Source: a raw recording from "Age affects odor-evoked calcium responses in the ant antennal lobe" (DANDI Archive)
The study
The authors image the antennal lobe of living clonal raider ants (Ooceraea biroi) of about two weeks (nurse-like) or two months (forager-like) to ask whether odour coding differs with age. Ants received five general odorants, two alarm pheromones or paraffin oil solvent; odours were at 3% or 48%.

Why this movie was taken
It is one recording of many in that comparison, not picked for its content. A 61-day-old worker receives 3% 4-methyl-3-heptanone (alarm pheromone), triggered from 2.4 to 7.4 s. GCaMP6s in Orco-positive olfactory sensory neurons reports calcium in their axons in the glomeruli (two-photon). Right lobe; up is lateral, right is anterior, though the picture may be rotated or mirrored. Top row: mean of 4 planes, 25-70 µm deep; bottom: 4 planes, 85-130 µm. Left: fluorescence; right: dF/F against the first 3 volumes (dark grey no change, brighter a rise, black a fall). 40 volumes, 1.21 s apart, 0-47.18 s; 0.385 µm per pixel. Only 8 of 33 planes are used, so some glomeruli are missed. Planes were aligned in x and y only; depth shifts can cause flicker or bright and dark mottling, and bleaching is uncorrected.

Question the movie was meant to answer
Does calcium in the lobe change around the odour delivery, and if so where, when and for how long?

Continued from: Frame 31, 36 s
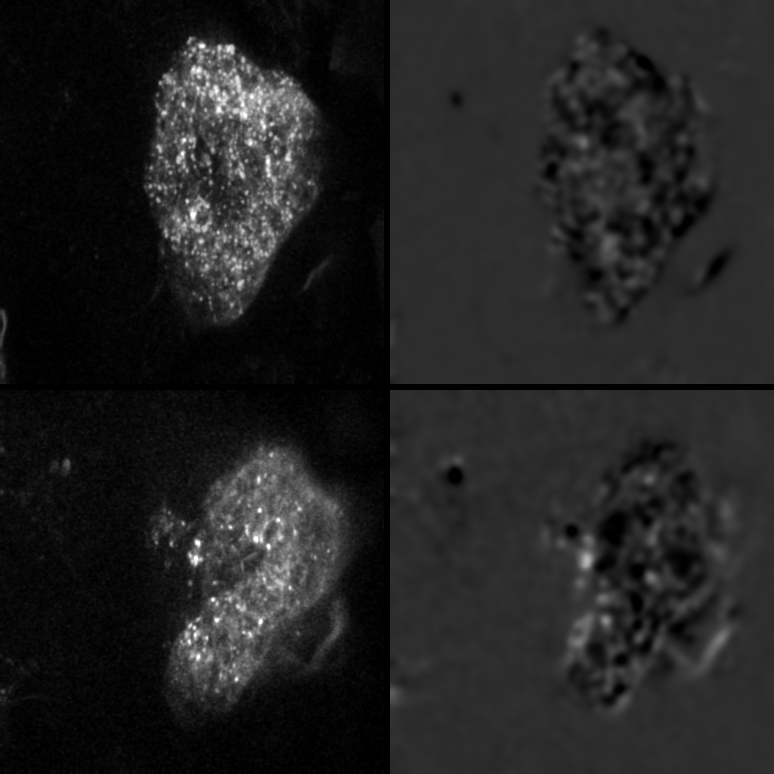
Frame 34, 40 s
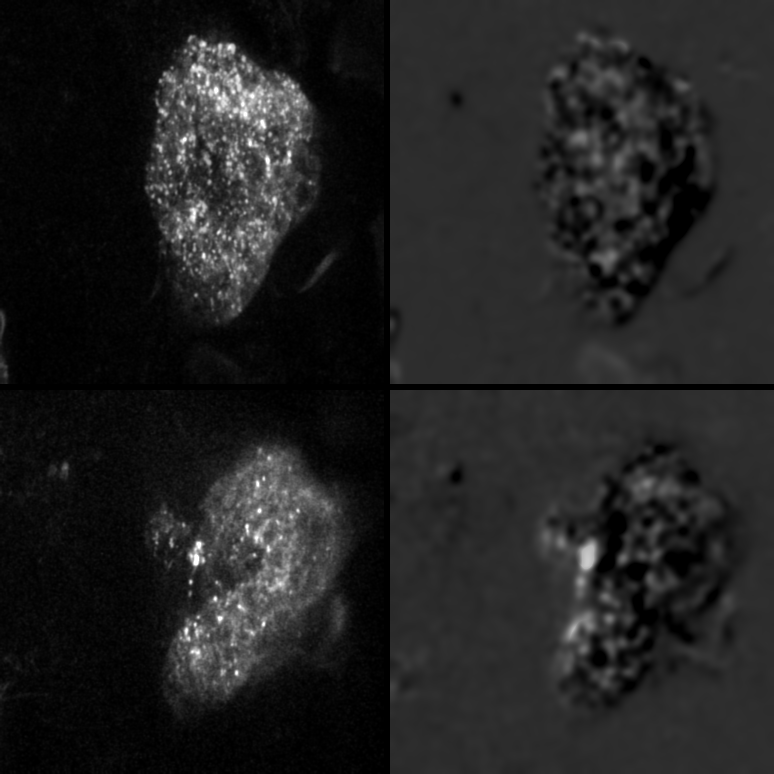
The posterior sensory axons show their strongest apparent calcium rise so far, climbing over four volumes to about 70% above rest, 30-33 s after the delivery trigger ended. Between 33 and 39 s the deep lobe comes back to almost the same view, yet the spot is about half as bright again, and a short beaded fibre running medially from it brightens too. Displacement of the lobe cannot easily do that, so calcium in the terminals and incoming axon of one receptor type is the likeliest cause. Spontaneous firing could drive it; a direct pheromone response this late is unlikely.

Movement continues around it. The strip beside the deep lobe fades while the spot keeps growing, so the two are independent. The falls beside the spot merge into a dark band from 39 s, probably an axon-poor gap left by slow drift. The neighbouring cluster swings from a fall at 38 s to a partial rise. Superficially, the anteromedial fall becomes a broad continuous band, and faint tissue emerges beyond the medial end, outside the neuropil, as a depth or tilt change would produce.

A small patch of rise returns in the lateral deep lobe amid mottling, too indistinct to revive sustained firing. No superficial glomerulus rises as a unit.

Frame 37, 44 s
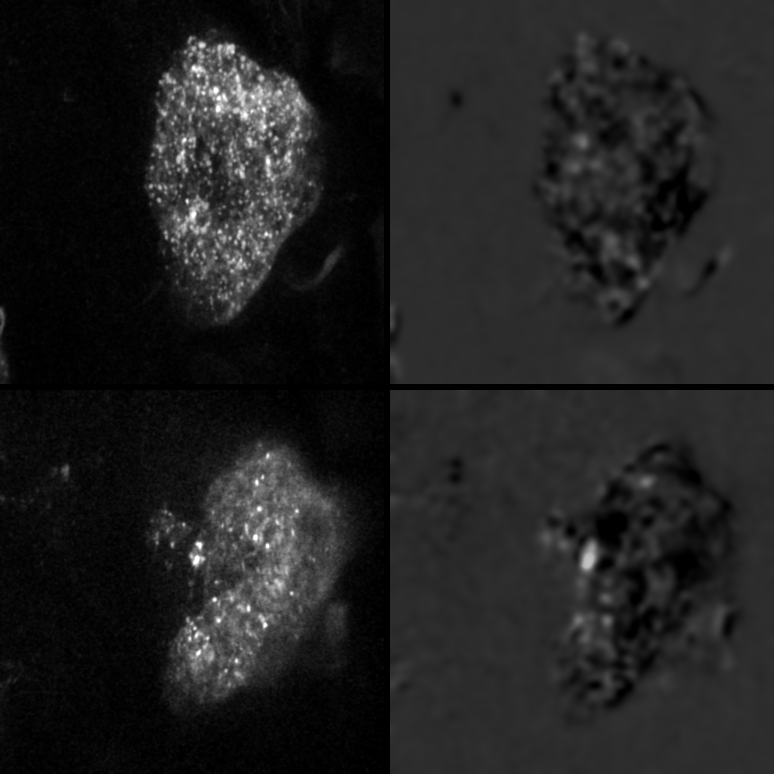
The lobe appears to rock between two positions on alternate volumes, while the posterior sensory axons hold their calcium rise at about half above rest, now 33-36 s after the delivery trigger ended. At 40 and 42 s the deep lobe is strongly mottled and the superficial anteromedial fall is continuous; at 41 and 44 s both weaken or break up. The strip beside the deep lobe turns from a fall to a rise and back to a paired fall and rise. Such alternation suggests movement as fast as the sampling, or faster, perhaps haemolymph pumping or muscle contraction.

The posterior spot narrows slightly and is a little brighter in the more mottled volumes, so rocking modulates it. The change is small beside the rise itself, and the spot stays bright at both positions. Continued firing in one receptor type therefore explains it better than displaced puncta, although nothing here records the spikes. The lateral deep patch also persists in all four volumes, so I dismissed it too readily, though it shrinks and started too late for a simple pheromone response. No superficial glomerulus rises as a unit.

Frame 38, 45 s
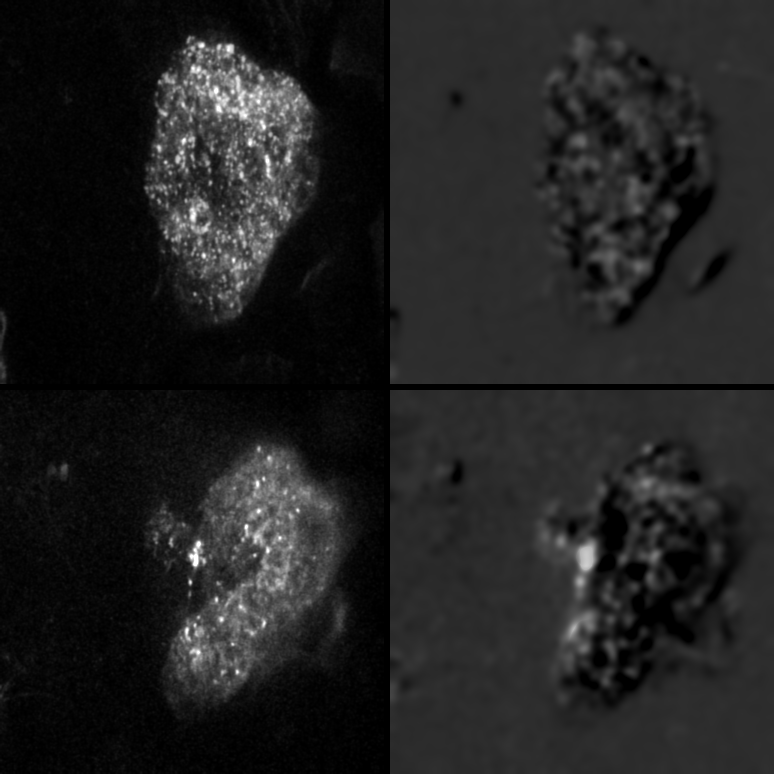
The posterior sensory axons brighten again, to about three quarters above rest some 37 s after the delivery trigger ended, as the lobe swings back to its strongly mottled state. The beaded row of puncta medial to the spot brightens with it, to roughly twice its resting level. Terminals and beads rising together suggest one axon, or a small bundle of one receptor type, loading with calcium. Some of the step since 44 s follows the rocking, but at 28 s, when nearby tissue looked similar, the spot was far dimmer, so movement is not the main cause.

Elsewhere at depth, rises line the posterior margin to the medial end, while falls deepen in the interior and anteriorly around an axon-poor mid-lobe gap. Superficially, the anteromedial fall becomes a continuous band again and the neighbouring strip almost disappears, which extends the volume-by-volume rocking.

The lateral deep rise spreads from a compact patch into an uneven band, less like one glomerulus. A ring of puncta stands out in the posterior superficial lobe, but without a matching unified rise it is probably anatomy, not activity.

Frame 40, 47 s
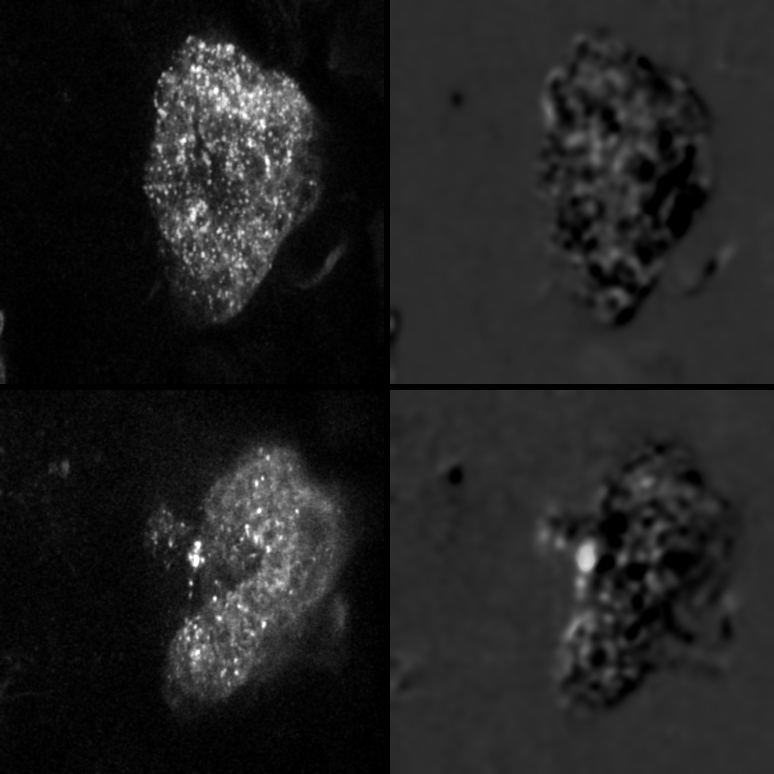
The recording ends with the posterior sensory axons at their brightest, about 80% above rest some 40 s after the trigger ended, and with no calcium rise that can be tied securely to the odour. The spot narrows at 46 s, then fills out, and the beaded fibre medial to it stays bright. Calcium in one receptor type explains this better than displaced puncta, but its strength so long after delivery points to spontaneous firing. The spot's earlier rise, which began during delivery, could have been spontaneous too.

The lobe is still moving. The superficial anteromedial fall stays continuous from 45 to 46 s, then the band breaks up and the adjoining strip regains its curved shape at 47 s, when the superficial lobe closely resembles its state at 0 s. The rocking is therefore not strictly volume by volume, as I had suggested. At depth the strip brightens at 46 s and turns to a fall at 47 s, so the two depths do not move in step.

The lateral deep band shrinks to a faint patch, and the superficial ring blurs as position changes, supporting anatomy. A responding glomerulus could also lie in the unsampled planes, so this trial does not show that the ant fails to detect the pheromone.

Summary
Orco-positive sensory neurons carry odour signals from the antenna to glomeruli, where spikes admit calcium that drives transmitter release. Here GCaMP6s in their axons shows a lobe that moves throughout and one small set of terminals that probably changes its calcium twice. Superficial mottling at 0-2 s, before odour could act, came mainly from a jump at 1 s. From about 5 s the superficial lobe again resembled its 0 s state. At depth, slow drift opened an axon-poor gap by about 13 s. Puncta at the deep lobe's posterior margin rose from 6 s, peaked near 15 s at almost half above rest, and fell back by 27 s. They jumped again at 36 s and ended about 80% above rest, together with a beaded fibre running medially from them. A weaker lateral deep rise began about 27 s, faded by 36 s and partly returned. The cause of the movement is unknown.

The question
Only partly answered. One small site in the deep lobe probably changes its calcium around delivery; a pheromone cause is not shown. Its first rise began 2.4-3.6 s after the trigger, lasted about 20 s, and was still a quarter above rest at 17 s, when the deep lobe lay close to its starting position. Its second, larger rise began 29 s after the trigger ended. Between 33 and 39 s the lobe looked almost identical, yet the spot became about half as bright again, so displacement is a poor explanation. Since the second rise came without odour, the first may also be spontaneous. In another trial of this ant with the same pheromone the matching spot did not rise, while with ethanol it rose up to about a third amid stronger movement. A slow course does not rule out odour: in a young ant given ethylpyrazine, many deep glomeruli rose strongly, peaked near 18 s and remained raised at 47 s. No other glomerulus here clearly exceeded the movement. Unsampled planes prevent concluding that there was no further response.

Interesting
1. The posterior terminals and their beaded fibre brighten together with no odour being delivered. Spontaneous firing in one axon, or a few axons of one receptor type, is the likeliest cause (moderate confidence). Developing sensory neurons of this species are spontaneously active in pupae [PMC13733831]; whether adult ones behave alike is unknown here. Long odour-free recordings with a calcium-insensitive red marker would test this.

2. The brain moves repeatedly, and the two depths are not always in step, so the lobe probably tilts or deforms (moderate confidence). Muscle contraction, gut movement or haemolymph pumping could drive it, and whether pheromone alters it is unknown. Faster imaging with simultaneous body video, across pheromone and solvent trials, would test this.

3. The deep lobe has an axon-poor interior, with a small cluster of puncta outside its posterior margin close to the active spot. The interior could be coarse neuropil with few sensory terminals, and the cluster a separate glomerular group or passing axons (both guesses). Synaptic counterstaining and tracing of Orco axons, including the beaded fibre, would identify them.

